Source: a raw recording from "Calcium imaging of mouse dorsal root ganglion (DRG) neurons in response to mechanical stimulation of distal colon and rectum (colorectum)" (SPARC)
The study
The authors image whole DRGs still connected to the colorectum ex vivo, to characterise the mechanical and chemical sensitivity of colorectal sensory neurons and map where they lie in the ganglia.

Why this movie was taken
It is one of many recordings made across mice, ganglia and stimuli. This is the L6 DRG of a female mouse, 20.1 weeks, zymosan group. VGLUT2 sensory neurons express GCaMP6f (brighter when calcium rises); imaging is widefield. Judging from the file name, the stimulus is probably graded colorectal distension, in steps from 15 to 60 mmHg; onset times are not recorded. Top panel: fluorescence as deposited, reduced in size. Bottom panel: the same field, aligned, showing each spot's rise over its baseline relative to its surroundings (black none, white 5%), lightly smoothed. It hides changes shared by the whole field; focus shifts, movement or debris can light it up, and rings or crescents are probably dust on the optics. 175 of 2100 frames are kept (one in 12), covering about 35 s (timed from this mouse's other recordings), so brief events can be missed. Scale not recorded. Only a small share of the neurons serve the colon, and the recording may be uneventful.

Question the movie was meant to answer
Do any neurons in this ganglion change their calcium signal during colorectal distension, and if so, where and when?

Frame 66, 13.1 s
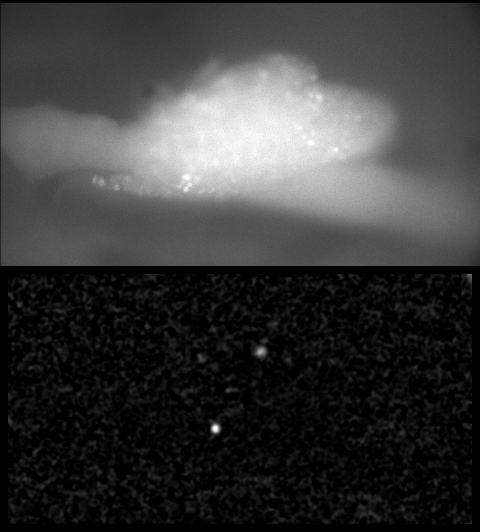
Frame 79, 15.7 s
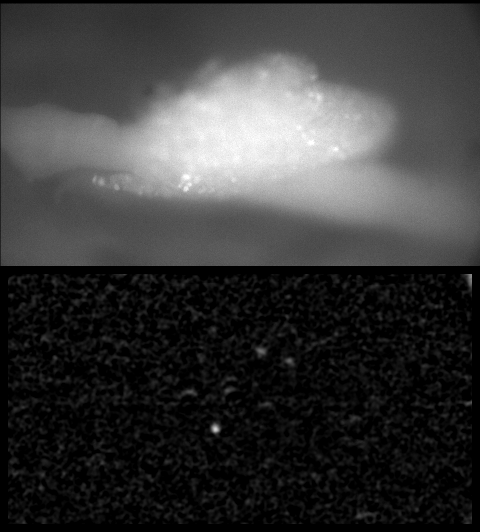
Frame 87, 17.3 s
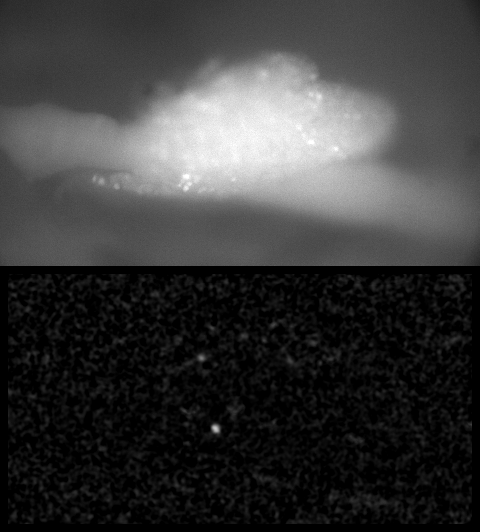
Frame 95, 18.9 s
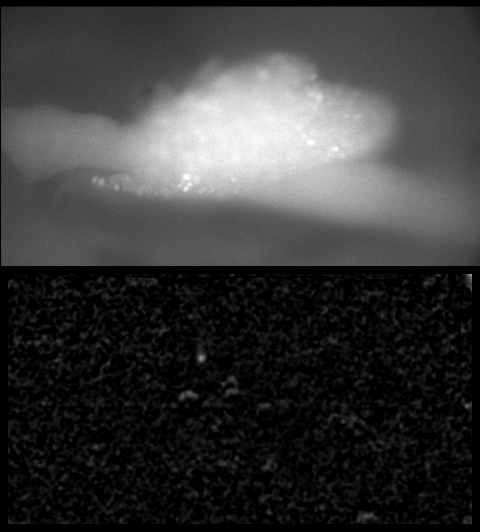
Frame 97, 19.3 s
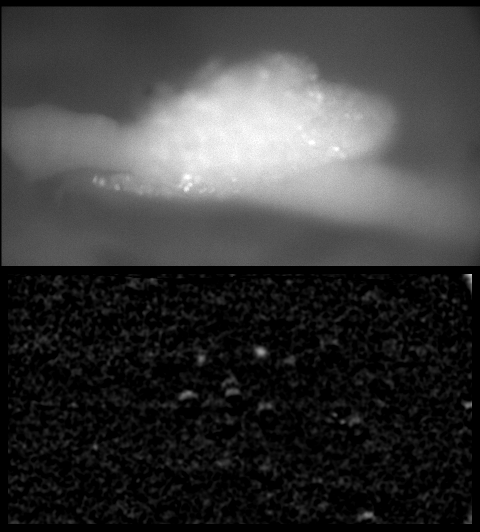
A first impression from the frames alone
A pull-locked neuron whose response does not grow, and fades sooner, as the pull gets larger. Seen: the second neuron bursts within about half a second of the pulls at about 12.5, 18.9 and 25.3 s. Each pull displaces the ganglion further, but the peaks do not increase (about 3.6, 3 and 3%). At the largest pull the signal is nearly gone by 28 s, while at comparable times in the earlier pulls a clear remnant is left. Established: many colonic stretch afferents raise their discharge with pressure until they saturate. Inference: the cell may signal the onset of stretch more than its size, or it may saturate early, or desensitise over closely spaced steps. At high pressure, wall compliance or spike failure before the soma could also shorten the somatic signal. Defocus at the largest pull could lower the apparent amplitude, so this needs checking.

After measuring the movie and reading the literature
Flat gut-stretch response repeats in one of two
In one recording a sensory neuron in a mouse ganglion flashes at each of three bowel stretches without growing brighter and fades fastest at the largest; of two other recordings of what is probably the same cell, one shows a flat response that comes late and then fades, and in the other the response grows and lasts.

Tests that could not be run come first: no firing rate, no run order, no descending or random steps, no full-rate file. Cause is therefore untested, and pressure cannot be separated from step order.

The claim was that one L6 neuron does not grow with stretch and fades sooner at the largest pull, perhaps because it signals stretch onset. The bursts are real in 3 of 3 plateaus. At most 1 of 1500 other tissue positions reaches the uncorrected rise. They are pulls 2 to 4: a smaller displacement precedes them, ending with a burst that lifts the next baseline.

Part of the falling peak is focus. Contrast of 18 neighbouring bright spots drops to 0.91, 0.83 and 0.70. Corrected peaks are 3.5, 3.2 and 3.2%; rises above the pre-step level are 2.2, 2.6 and 2.9%. The peak is flat, not shrinking, and modest growth cannot be excluded.

The faster fading is not focus. About half the peak remains 1.6-2.0 s later in steps 2 and 3 but 0.23 in step 4, while none of 18 neighbours loses half its contrast, and nothing reappears at release.

Does it repeat? Registration puts the evoked spot within about 1.3 px in two other distension runs at other focal planes, so it is probably the same cell. Lyr2_2d also has flat peaks, and also falls faster after its step-4 peak (0.45 left, against 0.68 and 0.74). I had wrongly put that fall down to release. But its step-4 peak comes late, and at 3-4 s after onset 0.80 of it remains. Lyr1_2d contradicts both parts: peaks climb 2.6, 3.2, 5.5% and the response is sustained. So each part is seen in 2 of 3 runs, and a short response to the largest step, timed from its onset, only here.

A fixed onset detector is not supported, since both other runs hold 0.57-0.85 of their peaks at 3-4 s. The best reading is an ordinary distension-sensitive afferent varying between runs, with focus loss flattening the display; it also brightens in a mucosal-flow run. Partial saturation and adaptation at high pressure remain open.

The authors warn that GCaMP magnitude is not a dependable measure of activity. The nearest paper opened, PMC6513768, describes graded-distension traces in a caption; I found no peak or decay analysis in the passages read, and figures were unavailable. This is one cell, three distension runs, one zymosan-group mouse; nothing wider is claimed.

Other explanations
Contributions below are not exclusive.
(a) Early saturation (about 30%). For: flat corrected peaks in 2 of 3 runs. Against: Lyr1_2d doubles from step 2 to step 4; by soma/ring ratio the same spot reaches about 5% here, 6.9% in Lyr2_2d and 6.6% under flow, so 5% is not an indicator ceiling, though planes differ.
(b) Adaptation or desensitisation at high pressure or over successive steps (about 25%, raised). For: faster post-peak fall in step 4 in 2 of 3 runs; 5-s mean falls 2.1, 1.8, 1.3% here. Against: Lyr1_2d; late step-4 peak in Lyr2_2d; order and pressure cannot be separated because steps always ascend.
(c) Phasic onset coding rather than size (8%). For: fast onset and decay in this run. Against: sustained responses at 3-4 s in both other runs (0.57-0.85 of peak).
(d) Focus alone makes both features (5%). Against: 0 of 18 neighbours lose half their contrast within step 4, and no rebound at release. The neighbours' depth relative to B is unknown.
(e) Spike failure or wall compliance: untested.
(f) Different neurons superposed at the matched spot in different planes (10%): would weaken the comparison.

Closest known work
PMC6513768 (opened) is nearest: same group, similar preparation, same 5-s steps; Fig 3B caption describes GCaMP traces to graded distension, and the text warns that transient magnitude varies between neurons. Differs: no peak-versus-pressure or decay analysis in the passages read. What is left as new: only a one-cell, three-run description of inconsistent amplitude and decay.
PMC7991386 (opened): same protocol and caution on amplitude.
PMC6288476 (review, passages): muscular afferents described as wide dynamic range; rapidly adapting distension responses for mesenteric afferents. Differs: spike recordings, other pathway for the adapting class.
PMC3791392 (passages): maintained calcium discharge of rectal afferent endings to stretch. Differs: endings, no pressure steps.
PMC2838514 and PMC7141966: tried, not available. Hartung and Gold 2020: known only as quoted in PMC7991386; a check opened an unrelated paper.

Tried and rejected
Could processing have produced it? The bursts are in the unsmoothed top panel, so not made by the display; the bottom panel's relative scaling and fixed baseline do hide focus loss. One frame in 12 (0.2 s) can miss brief peaks, so peak height is a lower bound. Lateral drift: residual mostly below 0.2 px. Saturation: at most 0.04% of pixels at 255. Dust: B is compact and away from crescents.
Against my reading: the Lyr2_2d post-peak fall (wrongly discounted in my first version); Gaussian flux of the evoked spot grows 437, 498, 621, which would favour growth, but the step-4 fit is contaminated by a nearby soma losing contrast; uncorrected wide aperture is flat without any correction; single-neighbour correction leaves step 4 anywhere from 2.7 to 4.1%, so modest growth or decline is possible; 5 of 1500 null positions reach the corrected step-4 rise; in Lyr1_2d 1 of 33 neighbours loses over half its contrast within step 4.
Cell C in the same run: corrected 2.6, 3.0, 2.8%, raw step 4 only 1.25%. Searches 23, 24, 25, 30, 31, 36 gave nothing closer.

